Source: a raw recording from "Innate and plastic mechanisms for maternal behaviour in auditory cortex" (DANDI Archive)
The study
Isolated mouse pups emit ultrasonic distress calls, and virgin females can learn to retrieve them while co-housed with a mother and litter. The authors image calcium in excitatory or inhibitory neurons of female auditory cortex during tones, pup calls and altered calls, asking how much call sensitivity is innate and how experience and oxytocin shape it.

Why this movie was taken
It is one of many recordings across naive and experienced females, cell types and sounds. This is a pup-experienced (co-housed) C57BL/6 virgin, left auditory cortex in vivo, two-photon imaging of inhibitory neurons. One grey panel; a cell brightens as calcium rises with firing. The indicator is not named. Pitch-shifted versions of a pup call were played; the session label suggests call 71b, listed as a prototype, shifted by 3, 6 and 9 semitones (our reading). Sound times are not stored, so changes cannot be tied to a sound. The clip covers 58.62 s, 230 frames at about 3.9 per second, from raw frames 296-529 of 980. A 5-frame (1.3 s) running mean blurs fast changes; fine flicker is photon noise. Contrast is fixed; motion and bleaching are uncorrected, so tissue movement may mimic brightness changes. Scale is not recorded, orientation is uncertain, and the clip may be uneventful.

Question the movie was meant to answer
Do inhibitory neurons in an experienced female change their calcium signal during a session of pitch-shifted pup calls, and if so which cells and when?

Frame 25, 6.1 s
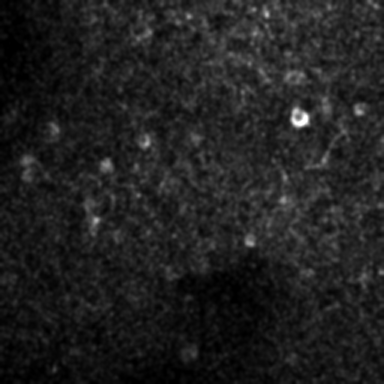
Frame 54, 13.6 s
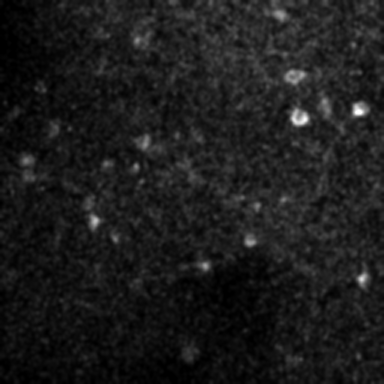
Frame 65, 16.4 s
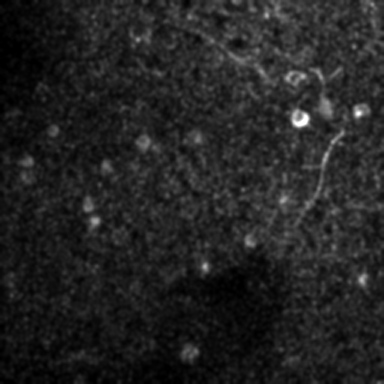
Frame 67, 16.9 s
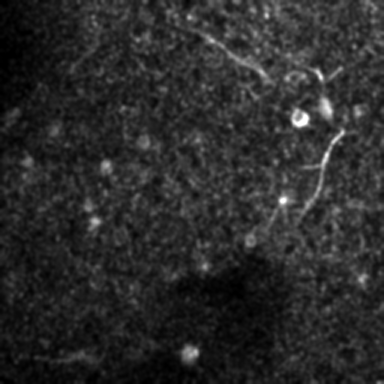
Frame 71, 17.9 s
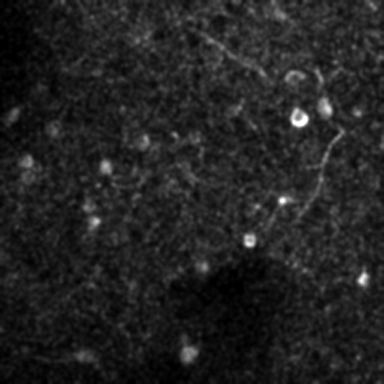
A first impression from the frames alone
The shared calcium rises fall on a 40-frame grid counted from the start of the recording. The noted onsets (5.9, 16.1, 26.4, 36.5, 46.8, 57.1 s), converted at about 3.9 frames/s and added to the clip's raw start (296, plus 2 for the centre of the running mean), land near raw frames 321, 361, 401, 441, 481 and 521. Each is about one frame after a multiple of 40. A cortical rhythm or breathing would have no reason to keep phase with the acquisition counter, so a frame-triggered sound, or arousal it evokes, is the best reading. This gives candidate sound times although none are stored. The running mean and the frame-index convention leave about two frames of uncertainty, so latency cannot be read.

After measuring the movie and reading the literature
Field-wide brightenings follow a hidden 40-frame timetable
In this mouse's auditory cortex the whole imaged field of inhibitory-cell fibres brightened at all six points of a 40-frame (10.24 s) timetable counted from the start of the recording, and three of four other pup-call movies share that timetable, so the likely cause is sounds played on a fixed schedule, although no log of the sounds was available to prove it.

Two tests that would settle the cause cannot be run: no trigger log is stored, and only excerpts of the recordings are available. What follows is the case without them.

In the main movie the inhibitory neuropil brightens at 6 of 6 multiples of 40 raw frames, each onset within one frame. The event at 480 is weak and no larger than the biggest off-grid rise, and two further rises fall off the grid. Period 40 survives correction for searching 46 periods (p = 0.017). The brightening picks out particular dendrites and cells, leaves some cells dimmer and adds far less to the dark vessel; image movement does not increase with it. The 5-frame running mean cannot create it: filtered noise reached comparable folding in 0 of 3000 runs. Excerpting does not create it either, because the phase follows the raw frame counter, not the start of each clip.

Six events could still be a 10-second rhythm, so other animals matter. Rises occur in 5 of 6 slots in EV44 pitch, 4 of 6 in EV40 pitch and 5 of 5 in EV31 tempo, but in 0 of 5 in EV44 tempo. Over all five call movies, failure included, phases agree with the raw counter (p = 0.015). Taken alone with the period unknown, EV44 pitch and EV31 tempo are not significant (p = 0.32, 0.23), and EV40 is compromised by movement (correlation 0.73). Their weight comes from meeting a period predicted from the main movie.

The pure-tone session does not follow 40 frames. It folds at 20 (corrected p = 0.0003) with 7 of 11 slots responding, as tuned responses to different tones would; this grid was chosen after seeing the trace. The record's frame totals fit both spacings: 24, 50 and 20 intervals of 40 plus 20, and 72 intervals of 20 plus 10.

The inference is that sounds were played every 10.24 s (calls) and 5.12 s (tones). Onsets in the main movie lie about one to two frames after the multiple; a trigger offset or silence in the sound file could account for that, so it is not a neural latency. Whether the field-wide rise is auditory drive or sound-evoked arousal is untested; small movements after sounds can drive cortex broadly.

The source paper could not be opened, but it measured call responses. Playback triggered from a two-photon system at 4 Hz on a fixed interval is established practice (PMC11538960). The biology is ordinary; what is left is a candidate sound schedule for archived recordings that lack one.

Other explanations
Spontaneous rhythm near 10 s, breathing or vasomotion: about 4%. Explains one clip, but not the shared phase with the raw counter in movies of three mice, nor the tone session's 20-frame spacing. One failing movie keeps it above zero.
Non-sound frame-locked artefact (light, gain, scanner pause): about 3%. Against: amplitudes vary, particular dendrites brighten and some cells dim; 4 of 11 tone slots stay at or below the off-grid level. Against me: the rise is roughly proportional over the field in the strongest events (tiles 0.38-0.76 at 320-400), as a gain change would look.
Tissue movement as the main cause: about 3% in the main movie. In EV40 neuropil correlates 0.73 with displacement, so that movie is weak evidence.
Sound-evoked arousal or whisker movement adding to the field-wide part: not excluded, perhaps 40%; needs face video, which is not available. It would still be sound-timed (PMC9905016).

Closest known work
Nearest: PMC11538960 (opened, passages). Two-photon GCaMP in auditory cortex at 4 Hz, playback controlled by a digital trigger from the two-photon system, 5 s interval, tones and vocalisation syllables. Same: frame-timed sounds and evoked calcium rises. Differs: P12-P21 mice, synapsin-driven GCaMP, known timing. What is left as new is only the recovered candidate schedule for these archive files.
PMC9905016 (opened, passages): sounds evoke stereotyped low-dimensional activity in visual cortex explained by small movements; differs in area and method.
PMC13326863 (opened, passages): two-photon imaging of excitatory auditory cortex cells with tones and whisker tracking; differs in cell type and measured movement.
PMC8387235 (opened, passages): auditory cortex photometry synchronised with pup-call playback; bulk signal, no inhibitory label.
PMC13321355 (opened, passages): cites the source study for pup-call plasticity; no stimulus grid in the passages read.

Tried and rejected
Cell-by-cell locking with automatic ROIs: grid change exceeded every off-grid offset in main, EV31 tempo, NV28 (barely) and EV44 tempo (1.02 v at most 0.92), but not in EV44 pitch (0.79 v 0.83) or EV40 pitch (0.73 v 0.84). So cells and neuropil disagree in three movies and the claim is limited to neuropil. Assigning pitch to trials from which cells respond: correlations 0.10-0.85, strongest for 360 v 400; unreadable without a stimulus order. EV44 tempo: 0 of 5 slots, VS40 0.15. My first report said 9 tone slots responded; the count is 7 of 11, plus an incomplete weak one at 480. Its title said brain-wide; only one imaged field was seen.

